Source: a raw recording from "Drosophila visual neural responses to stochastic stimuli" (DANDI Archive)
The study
The authors imaged neurons of the motion-detection circuit in the optic lobe of living fruit flies viewing visual stimuli. They altered ion channel expression in single cell types to ask how the timing of excitatory and inhibitory inputs sets the speed tuning of motion detection. Mi1 is one of the excitatory medulla inputs to T4, a direction-selective cell for light edges.

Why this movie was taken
It is one of many recordings, not chosen for what it shows, and may be uneventful. It is a control female (Mi1_GC6f, no manipulation listed); other recordings have altered potassium channels in Mi1. Mi1 neurons express GCaMP6f, brighter when calcium rises. One grey fluorescence panel, two-photon, 930 nm excitation. The clip covers 0 to 59.69 s (raw frames 363-1142 of 11576), with 4 raw frames averaged per movie frame, about 0.31 s apart at the stated 13 Hz (the series header says 3 Hz, taken as an error). Averaging hides faster changes. Contrast is fixed; 1 px smoothing; no bleaching correction. Stored frames appear already motion-corrected, so black margins or jumps can occur. Stripes or uniform flicker are probably stray stimulus light. Scale, orientation, and stimulus identity and times are not given; no structures are labelled.

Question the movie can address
Does Mi1 fluorescence change during the clip, and if so where, when and how uniformly?

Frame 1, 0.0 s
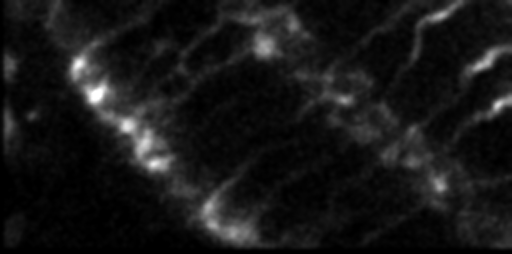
Mi1 neurons are columnar cells that carry brightness increments through the medulla, roughly one per visual column, so neighbouring cells report neighbouring points in space. From other work, light hyperpolarises L1, which lowers its inhibitory glutamate release. Mi1 then depolarises in a graded way, calcium enters, and its terminals release acetylcholine onto T4 dendrites in layer M10. T4 compares this excitation with differently timed excitatory and inhibitory inputs to extract direction, so the time course of Mi1 calcium matters for speed tuning. This control fly shows that signal with potassium channels unmanipulated.

The arbors form two roughly parallel bands joined by thin neurites, with thicker neurites continuing beyond the fainter band. The compact, bright varicosities are probably the M9/M10 output terminals, the looser meshwork the M5 arbors, and the thick neurites run toward M1; this layer assignment is my inference, since nothing is labelled.

GCaMP6f is already detectable in all these compartments, strongest in several terminals and in the distal neurites, while other columns are dim. One frame cannot separate higher calcium from more indicator, denser membrane or better focus. This is therefore a starting level, and only later changes within the same terminal can reveal activity.

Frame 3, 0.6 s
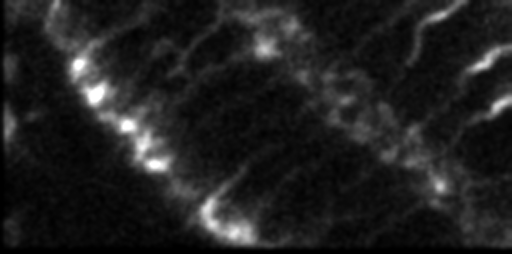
Mi1 is probably answering a step of light here. Between 0.3 and 0.6 s the output terminals brighten together, and in the same step the whole field, including the dark areas outside the arbors, gains a small even glow. A glow that adds equally everywhere fits stimulus light leaking into the detector, so it may mark when the screen brightened, although no stimulus times are given. It is several times too weak to explain the terminals' gain. The hooked terminal at the far end of the presumed M9/M10 band rises by about half, the middle varicosity by about a third, the lower varicosities by about a quarter and the upper pair somewhat less.

The compact spots of the presumed M5 meshwork and the lower distal neurites also brighten by about a quarter, whereas the diffuse meshwork gains little once the glow is allowed for. In other work Mi1 calcium rises transiently at light onset [PMC6845231]; calcium entry near release sites would raise acetylcholine release onto T4. Some thin connecting neurites change as well, so a slight depth shift may add to the rise, and one coincidence cannot prove that light drove the cells.

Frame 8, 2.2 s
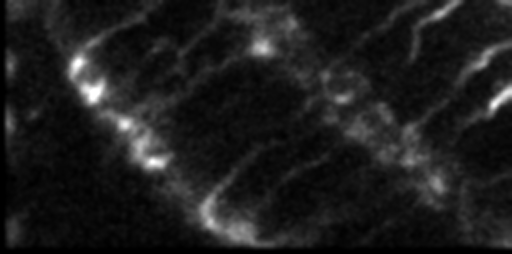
The Mi1 terminals adapt, as far as the fluorescence shows, while the light appears to stay on. They remain bright until about 1.5 s, dim together by 1.8 s and hold a lower level at 2.2 s, yet the even background glow that arrived with the rise is unchanged throughout. The middle varicosity and the hooked terminal lose about a quarter of their signal, the lower varicosities and upper pair rather less. The diffuse M5 meshwork keeps most of its signal, and the distal neurites fluctuate without a lasting fall.

A peak followed by a lower plateau is the known Mi1 response to sustained light: calcium rises transiently and settles within about 2 s [PMC6845231], and inhibitory feedback from the GABAergic neuron C2 limits the peak [PMC13211874]. If that is happening here, calcium entry falls as Mi1 partly repolarises and acetylcholine release onto T4 drops to a lower sustained level. GCaMP6f lags calcium, so the true decline was probably faster.

Depth movement could still contribute, because several connecting neurites emerge between the bands and the meshwork's ring sharpens.

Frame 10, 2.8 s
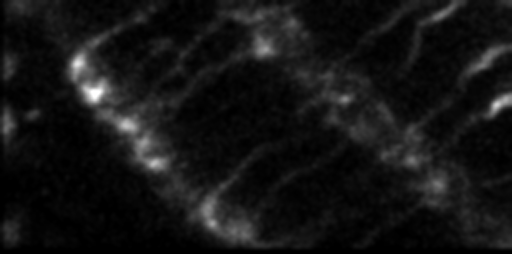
Mi1 calcium probably falls here as the light goes off. The even background glow, steady since 0.6 s, is about half gone at 2.5 s and absent by 2.8 s, and the arbors lose signal over the same half second. The lower varicosities and the hooked terminal dim by about 30%, the middle varicosity by about 15% and the brighter of the upper pair by about 12%, several times more than the lost glow can account for. The diffuse M5 meshwork, its upper compact spot and the distal neurites dim too.

In other work Mi1 calcium returns to baseline when light goes off [PMC13211874]. L1 would depolarise and release glutamate, Mi1 would repolarise, and acetylcholine release onto T4 would fall. The rise, plateau and fall now follow one roughly two-second pulse of light, which is better support for a visual response than any single step. The coincidence rests on one pulse, however, and the imaged plane also wavers: two connecting neurites become easier to follow while the meshwork's ring loses definition, so some of the loss may be focus.

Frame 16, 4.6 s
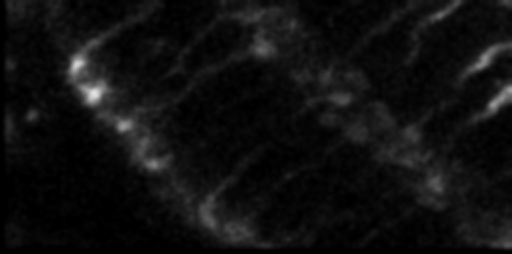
The Mi1 arbors go on losing signal after the glow has gone, which fits calcium settling to a lower level in dimmer surroundings. From 2.8 to 4.6 s the lower varicosities and hooked terminal lose about 40% and the middle varicosity about a third. The brighter of the upper pair holds until about 4.0 s and then drops, ending about a fifth lower. The upper compact spot of the presumed M5 meshwork falls as much as the terminals, and the diffuse meshwork falls by about a quarter. GCaMP6f sheds calcium in a few tenths of a second, so a decline lasting two seconds would have to reflect slowly falling calcium or drifting tissue. If it is calcium, tonic acetylcholine release onto T4 is shrinking.

The distal neurites end only slightly dimmer, one of them after a brief gain at 3.4-4.0 s, so the loss is strongest in the arbors. That argues against bleaching as the main cause. Connecting neurites still fade and reappear from frame to frame, so the imaged depth is probably wavering.

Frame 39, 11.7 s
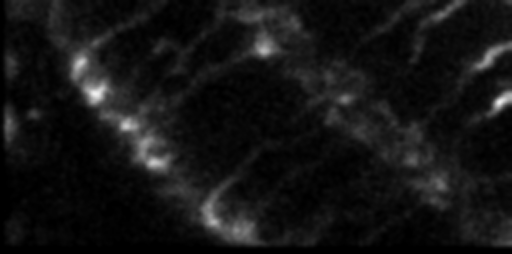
The Mi1 output terminals rest at a low floor until about 8.9 s and then step up together, a good candidate for a calcium rise shared across columns. Between 8.9 and 9.5 s the middle varicosity doubles, the lower varicosities gain about three quarters, and the hooked terminal gains nearly half. The upper pair gains about a quarter. The upper compact spot of the presumed M5 meshwork rises by about 60%, but the diffuse meshwork by only a tenth, and the distal neurites scarcely change. The lower varicosities and middle varicosity then sag at 10.5-11.1 s and climb again by 11.7 s, while the hooked terminal keeps creeping upward. Earlier, at 5.2-5.5 s, the lower varicosities and upper M5 spot briefly brightened on their own.

A depolarisation of Mi1 would open calcium channels and raise graded acetylcholine release onto T4. Unlike at 0.6 s, no even background glow accompanies the step, so nothing in the images marks a light change; a pattern that leaks little light, or network drive, could still be responsible. The recovery shows that bleaching did not cause the earlier fall. Upper connecting neurites fade and return, so depth movement still contributes.

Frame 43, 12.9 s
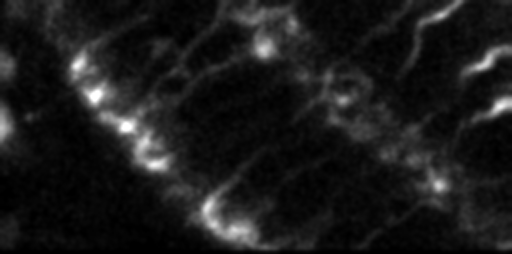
The Mi1 terminals, steady until 12.3 s, brighten together, and calcium and clearer imaging of the tissue probably both contribute. The lower varicosities lead, rising by a fifth at 12.6 s before the meshwork and hooked neurite change. By 12.9 s the lower and middle varicosities and hooked terminal stand about 40-60% above their 12.3 s level, the upper pair about 15-20%. In the presumed M5 meshwork the lowest compact spot gains about three quarters, the upper spot a third and the diffuse meshwork a quarter.

A shared depolarisation could open calcium channels in neighbouring columns at once and raise acetylcholine release onto T4. No even background glow appears, so a light change is not indicated. The distal neurites and the rounded bodies beyond the terminals brighten as well, a ring resolves in the meshwork, several connecting neurites become crisp, and the shifting black margin shows sideways movement. That could be a rise throughout the cells, or less motion blur within the averaged frames. The head start of the lower varicosities favours some calcium, and a terminal signal that outlasts the sharpening would too.

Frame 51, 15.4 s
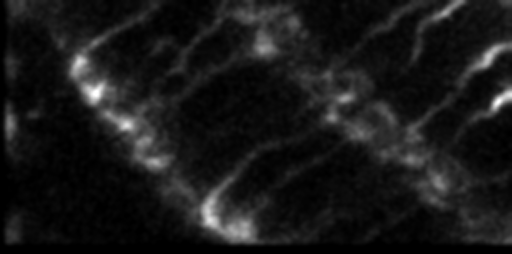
The Mi1 terminals climb to their brightest level so far at about 13.2-13.5 s and then lose signal through 15.4 s, as falling calcium would predict. The middle varicosity loses about a third of its peak and the lower varicosities nearly half. The brighter of the upper pair and the hooked terminal lose only about a fifth, the hooked terminal staying near its peak until 14.5 s. The compact spots in the presumed M5 meshwork dim too, whereas the diffuse meshwork and the hooked terminal's neurite do not peak until about 14.5 s. If Mi1 is repolarising, calcium clearance would lower acetylcholine release onto T4, but the columns and compartments are plainly out of step.

The terminals stay bright after the meshwork ring softens at 13.8 s, which modestly favours calcium in the preceding rise. As the lower varicosities dim, the hooked terminal's neurite can be followed toward the meshwork, a distal neurite becomes traceable into it, and the black margins widen, so the brain has moved. The hooked terminal is still bright in this position, so the position does not make every terminal look dim, though it may deepen the loss in some.

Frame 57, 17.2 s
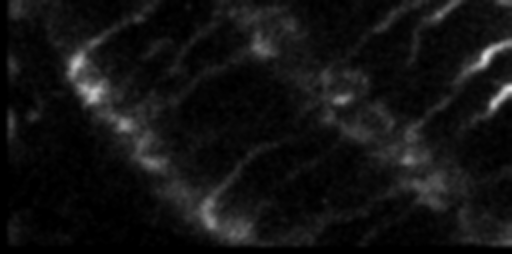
The Mi1 output terminals rebound briefly and then lose signal together over about a second, a better candidate for falling calcium than the previous decline. At 15.7 s the lower varicosities gain up to a third, and the middle varicosity and brighter of the upper pair follow by 16.0 s. From 16.3 to 17.2 s the fall is steep: the middle and lower varicosities and the hooked terminal end over 40% below their 16.0 s level. These terminals keep nearly the same outlines as they fade, as expected if less calcium is bound to the GCaMP6f inside them. The brighter of the upper pair holds until about 16.6 s and then drops, and much of the presumed M5 meshwork weakens too. Repolarising Mi1 cells would close calcium channels while pumps clear the ion, lowering acetylcholine release onto T4.

The lower distal neurites stay bright until 16.9 s, so neither bleaching nor a uniform loss of light explains the fall, though the uppermost one dims. Depth movement still contributes: a thin neurite near the hooked terminal emerges while others fade.

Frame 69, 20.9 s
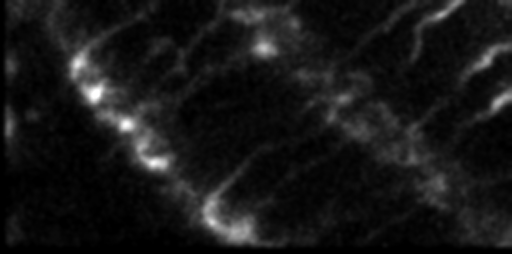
The Mi1 output terminals probably undergo a rapid calcium rise shared across several columns. They stay low from 17.2 to 20.3 s, apart from a small bump in the hooked terminal near 19.1 s, and then brighten together over 0.6 s. The lower varicosities about double, the hooked terminal gains about 80% and the middle varicosity about 70%, each keeping roughly its position and outline, while the upper pair gains about a third. Depolarisation would open calcium channels near release sites and increase graded acetylcholine release onto T4. A brightness increment could drive this, but no even background glow marks one.

The presumed M5 meshwork responds unevenly: its upper compact spot rises by nearly 90%, as much as the terminals, while the ring and diffuse meshwork gain about a quarter and the lowest spot hardly changes. The distal neurites disagree: the uppermost brightens by about 30%, but the two lower ones do not and are dimmer than at 19.7 s. A general gain in light would have raised them all. Some connecting neurites still change, so movement may exaggerate the rise.

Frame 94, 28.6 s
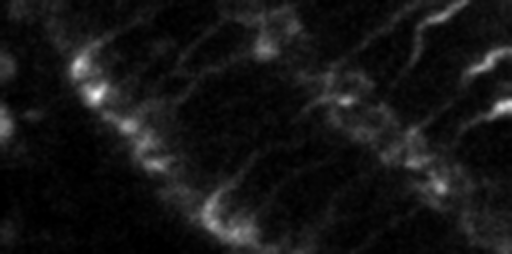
The Mi1 output terminals lose calcium unevenly, if their signal is calcium, with several small renewed rises on the way. The lower varicosities drop by a quarter by 22.2 s. The hooked terminal dips at 21.2 s, then climbs to its highest level of the interval at 22.8-23.1 s together with the middle varicosity and upper pair, and loses about a third by 24.6 s. The middle varicosity rebounds at 24.3-24.6 s and is low by 25.5 s. The lower varicosities and the upper M5 spot brighten briefly again at 25.8 s, and the lower varicosities once more at 27.7 s. The brighter of the upper pair ends nearly a fifth below its 20.9 s level. Repeated partial depolarisations could keep topping up calcium and acetylcholine release onto T4, which would also explain why the overall fall is much slower than GCaMP6f's unbinding.

Drift is a serious rival: sideways movement brings more tissue beyond the terminals into view by 25.8 s. By 28.6 s the ring and lowest spot of the M5 meshwork are brighter while the terminals and upper spot remain low. That excludes bleaching or general dimming as the main cause, but fits either different activity among compartments or a tilted change of focus.

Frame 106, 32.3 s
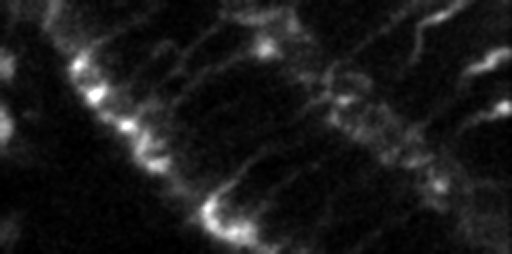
The Mi1 output terminals probably undergo another rapid calcium rise shared across columns, the largest step in terminal signal so far. They keep sinking to a low at about 31.4 s, then brighten together through 32.0 and 32.3 s. The hooked terminal more than doubles, the middle and lower varicosities roughly double, and this time the upper pair joins in with gains of about half. A common depolarisation would open their calcium channels and raise acetylcholine release onto T4; the trigger remains unknown, since no even background glow accompanies the step.

The hooked terminal and its neurite had nearly the same shape at 28.6 s while much dimmer, so tissue position alone is a poor explanation. The presumed M5 meshwork takes part: its upper compact spot gains about 60%, the ring about half and the diffuse meshwork a third, though the lowest spot changes little. The two lower distal neurites do not brighten and the uppermost gains only slightly, which argues against a general light increase. Some depth shift is still likely, because a process at the upper end of the terminal band and several connecting neurites become clearer.

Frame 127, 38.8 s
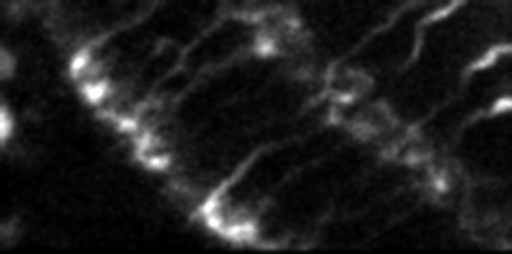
The Mi1 output terminals stay bright for more than six seconds after the rise at 32.3 s and even climb again, rather than returning to their earlier low. An isolated transient should fade from GCaMP6f much sooner, so if calcium caused the rise, Mi1 is probably held depolarised or repeatedly driven, with continuing graded acetylcholine release onto T4. The hooked terminal and lower varicosities sag slightly by 34.5-36.3 s. Then at 36.6 s the terminals and upper M5 spot brighten together, the lower varicosities by up to a third. The middle varicosity is brightest near 37 s, whereas the hooked terminal and its neurite go on rising to a peak at 38.8 s, so neighbouring columns are not locked together.

The diffuse M5 meshwork also climbs to a peak near 37 s. The distal neurites brighten at 33.2 s, dim at 34.5-34.8 s and become bright again by 37.5-38.8 s, while a thin process linking one to the meshwork sharpens and fades, so shifting depth probably shapes part of this fluctuation. The hooked terminal is brightest exactly when its neurite is long and bright.

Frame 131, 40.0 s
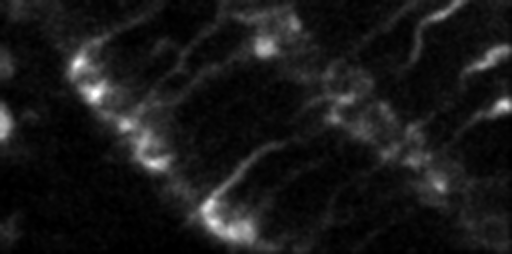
The Mi1 cells lose signal together here, ending the prolonged bright phase that followed the 32.3 s rise. From 38.8 to 40.0 s the middle varicosity falls by about 30% and the hooked terminal, lower varicosities and upper pair by about 20%, all keeping their general outlines. The brighter of the upper pair declines along with the others from 39.4 s. Repolarisation would close calcium channels while pumps and exchangers clear the ion, reducing graded acetylcholine release onto T4, and a decline over about a second is compatible with GCaMP6f's known kinetics.

Unlike several earlier changes, this one is not confined to the terminals. The meshwork ring falls by a quarter, its lowest spot likewise, and all three distal neurites by about a fifth, with the upper M5 spot the least affected. That pattern would fit calcium falling through whole cells, but also a drift out of focus. The hooked terminal's neurite stays long and nearly as bright, so neither a loss of light nor simple loss of that cell from view explains the fall. A connecting neurite at the ring fades and bodies beyond the terminals dim, so a depth shift probably adds to it.

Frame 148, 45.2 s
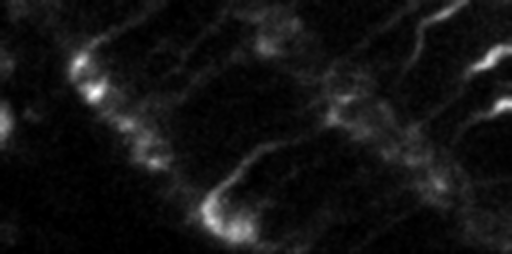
The Mi1 output terminals do not regain the 32.3 s level, but they rebound partly and then fall again, and the columns follow different courses. The middle and lower varicosities sink until about 42.2 s, recover by 43.7-44.0 s, the lower ones by about a third, and then lose a third or more by 45.2 s. The hooked terminal instead stays high, regaining nearly its late bright-phase level at 44.0 s before losing a quarter. The upper member of the upper pair brightens alone at 41.2-41.5 s and then drops. Neighbouring columns may differ in visual input, or in indicator content and focus.

The shared rebound at 43.4-44.0 s is smaller than the earlier rises but appears in all the terminals, so a brief partial depolarisation with renewed acetylcholine release onto T4 is possible. The upper compact spot of the presumed M5 meshwork rises and falls with it, losing 40% by 45.2 s. Connecting neurites and meshwork detail fade with that last drop while one distal neurite brightens. That opposition rules out bleaching as the main cause and makes a tilted depth shift a likely contributor.

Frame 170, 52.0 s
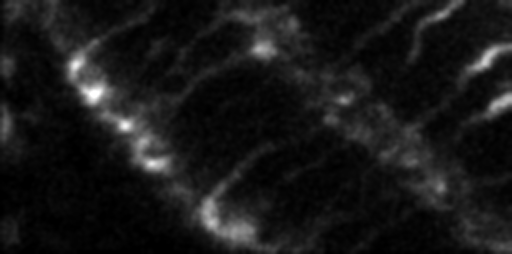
The Mi1 output terminals probably undergo another calcium rise shared across columns, building over about a second and a half. Before it they stay low from 45.2 s, with one exception: at 46.8-47.1 s the hooked terminal alone brightens by about 30% for half a second, with its neurite and outline little changed, which is the best hint so far of activity in a single column. From 50.5 to 52.0 s the middle and lower varicosities gain about 50-70% and the upper pair about 30%. The lower varicosities have nearly the same outline just before and after, which favours more calcium-bound GCaMP6f over new membrane entering focus. A common depolarisation would open calcium channels and renew stronger acetylcholine release onto T4; the trigger is unknown.

The rise is less uniform than at 32.3 s: the hooked terminal recovers only modestly and stays dimmer than at 45.2 s. Its neurite had already faded by 49.8 s, so poor focus could mask its response. The upper compact spot of the presumed M5 meshwork gains about half, but the diffuse meshwork little. Connecting neurites also sharpen, so movement may exaggerate the rise.

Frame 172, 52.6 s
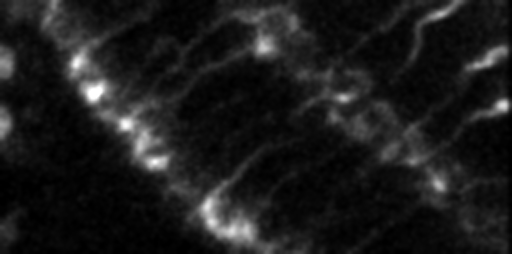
The Mi1 output terminals rise further here, and the change now spreads through most of the arbors. From 52.0 to 52.6 s the lower varicosities gain about 10-35%, the middle varicosity about 20% and the hooked terminal, which had lagged, nearly 30%. The upper pair gains about 10%. If calcium is responsible, graded acetylcholine release onto T4 is still increasing, and the hooked column joins its neighbours about half a second late.

Tissue movement is a strong rival, as at 12.9 s. In the same step the presumed M5 ring and lowest spot brighten by about a third, the diffuse meshwork by a quarter, several connecting neurites become crisp, and rounded bodies beyond the terminals, of unknown identity, come into fuller view as the brain shifts sideways. The two lower distal neurites do not brighten, so a general increase in light is unlikely, and no even background glow appears. The hooked terminal brightens and sharpens together, which fits my suggestion that poor focus was masking its signal, although a delayed calcium rise there remains possible.

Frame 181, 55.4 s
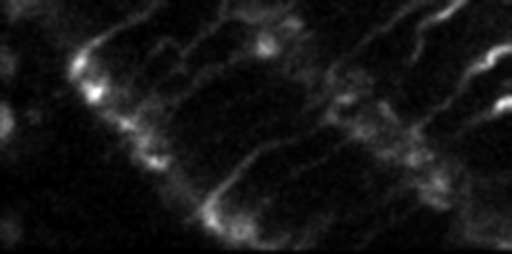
The Mi1 cells reach a shared peak at about 53-54 s and then lose signal, ending an elevation of about three seconds. The middle and lower varicosities stay level until 53.8 s, while the hooked terminal's bend and the diffuse M5 meshwork go on brightening by about a quarter to 53.5 s. The main fall runs from 54.5 to 55.4 s: the middle varicosity loses over a third, the lower varicosities about a third, the hooked terminal over a quarter, and the brighter of the upper pair only about 15%. Repolarisation would close calcium channels and reduce graded acetylcholine release onto T4.

The presumed M5 meshwork follows, its compact upper spot and ring losing about a quarter in that second. Of the distal neurites, two have already dimmed from their 53.2-53.5 s peak, but the lower ones hold during the main fall, which argues against bleaching or a general loss of light. The imaged plane also moves: the upper pair's neurite is clear by 53.5 s and the hooked terminal's neurite reaches the meshwork by 54.5 s, before the main fall, while meshwork spots and upper connecting neurites soften during it. Changing focus probably deepens the loss.

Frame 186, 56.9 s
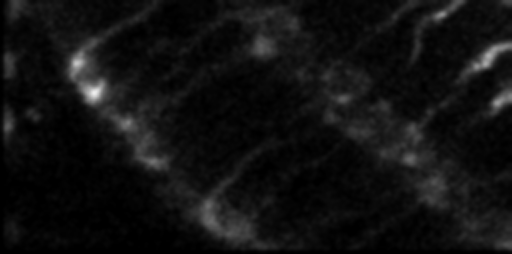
The Mi1 output terminals continue the decline that began at 54.5 s, and falling calcium and changing focus probably both contribute. From 55.4 to 56.9 s the lower varicosities and hooked terminal lose close to 40% more and the middle varicosity about 30%, while the brighter of the upper pair loses about a sixth. The upper compact spot of the presumed M5 meshwork falls as much as the terminals. If calcium is still falling, Mi1 is returning toward the weaker acetylcholine release onto T4 inferred for the earlier low phases. The smaller loss in the upper pair argues against a uniform loss of light.

Unlike at 40.0 s, the hooked terminal's neurite fades along with its terminal, by a similar fraction. Either that cell is slipping from the imaged plane, or calcium is falling in its neurite too. The connecting neurites soften and the lower distal neurite swells and then dims, and a black margin appears by 56.0 s, showing sideways movement. A calcium fall throughout the cells could dim several compartments, but would not explain changes in neurite shape.

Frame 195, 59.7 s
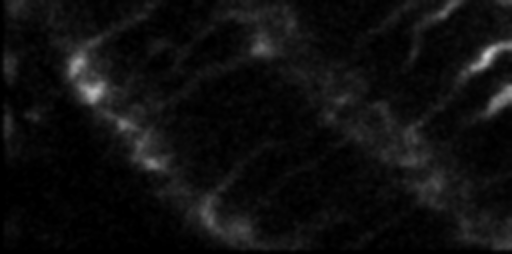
The Mi1 output terminals stay in the lower state that followed the 52-54 s elevation, and by 59.7 s they are about as dim as at 7-8 s. There is no new shared rise of the earlier size. The middle varicosity gains about a third at 58.2-58.8 s, with a smaller bump in the lower varicosities at 58.2 s, and both fade again. Thin connecting neurites come and go around them, so this could be focus or a brief calcium event. The hooked terminal's neurite can be followed toward the presumed M5 meshwork at 58.8 s, yet its terminal stays dim, so lower calcium is a reasonable part of its decline. The meshwork also loses detail, while the lower distal neurites stay bright and one repeatedly broadens and narrows, as depth movement would produce.

Across the clip, the middle, lower and hooked terminals and the upper compact M5 spot change most. The elevation at 0.6-2.2 s is the only one that coincides with a background glow of probable stimulus light. Strong rises also come at 9.5, 12.6-13.5, 20.3-20.9, 31.7-32.3 and 50.5-53 s. They are shared but uneven, and without stimulus times or a calcium-insensitive marker neither their cause nor their true size can be settled.

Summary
Mi1 cells carry brightness increments through the medulla. From other work, light depolarises Mi1, calcium enters and its terminals release acetylcholine onto T4. GCaMP6f reports that calcium here, in presumed M9/M10 terminals, M5 meshwork and distal neurites.

The clip opens with the best candidate visual response. An even background glow, probably leaked stimulus light, lasts from about 0.5 to 2.5 s. The terminals brighten as it begins, sag to a lower level while it lasts and fall as it ends, the transient, plateau and offset known for Mi1 [PMC6845231, PMC13211874]. After a floor until 8.9 s they rise, without any such glow, at 9.5, 12.6-13.5, 20.3-20.9, 31.7-32.3 and 50.5-53 s. The fourth rise stays high until a shared fall at 39-40 s, and the last falls from 54.5 s. The middle, lower and hooked terminals and the upper M5 spot vary two- to threefold, the rest of the meshwork somewhat less than twofold, and the upper pair and distal neurites about 1.6-fold. Shape in the terminals changes little across these steps, so movement is unlikely to be the whole cause, though depth and sideways shifts recur. If these changes are calcium, graded acetylcholine release probably rose and fell with them.

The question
Yes: Mi1 fluorescence clearly changes, most in the terminals. The clearest rises are 0.3-0.6, 8.9-9.5, 12.3-13.2, 20.3-20.9, 31.7-32.3 and 50.5-52.6 s; the clearest falls are 2.2-2.8, 16.0-17.2, 39.1-40.3 and 54.5-55.4 s. They are shared but not uniform: the hooked terminal lags at 52 s and brightens alone at 46.8-47.1 s, and the lower varicosities lead at 12.6 s. The meshwork and distal neurites partly follow; the fall at 39-40 s includes all of them.

How much is calcium remains unsettled, because movement accompanies many steps. Stimulus times are not given, and only the first elevation has a light cue, seen once.

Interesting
One elevation follows apparent light and the others do not. The later ones could be driven by patterns that leak little light: in another control recording, activity sweeps from column to column, as a moving edge would produce, with little change in the background. Confidence is moderate for the light pulse, low for the cause of the rest. Aligning the stimulus record would test it.

Responses may differ within Mi1. At 20.9 s the upper M5 spot nearly doubles, like the terminals, while the diffuse meshwork gains a fifth and the lower distal neurites do not brighten. Calcium entry could be local, but in that other control the M5 arbors respond about as strongly as the terminals, so a plane that samples different columns in different layers may explain it. Confidence is low. Tracing each column through a fast volume would test it.

Neighbouring terminals differ. At 45.2 s the middle varicosity is dim while the hooked terminal remains fairly bright. Columns could receive different input, or indicator level and focus could differ. Confidence is low to moderate. Mapping receptive fields with a calcium-insensitive red marker in the same cells would test this.

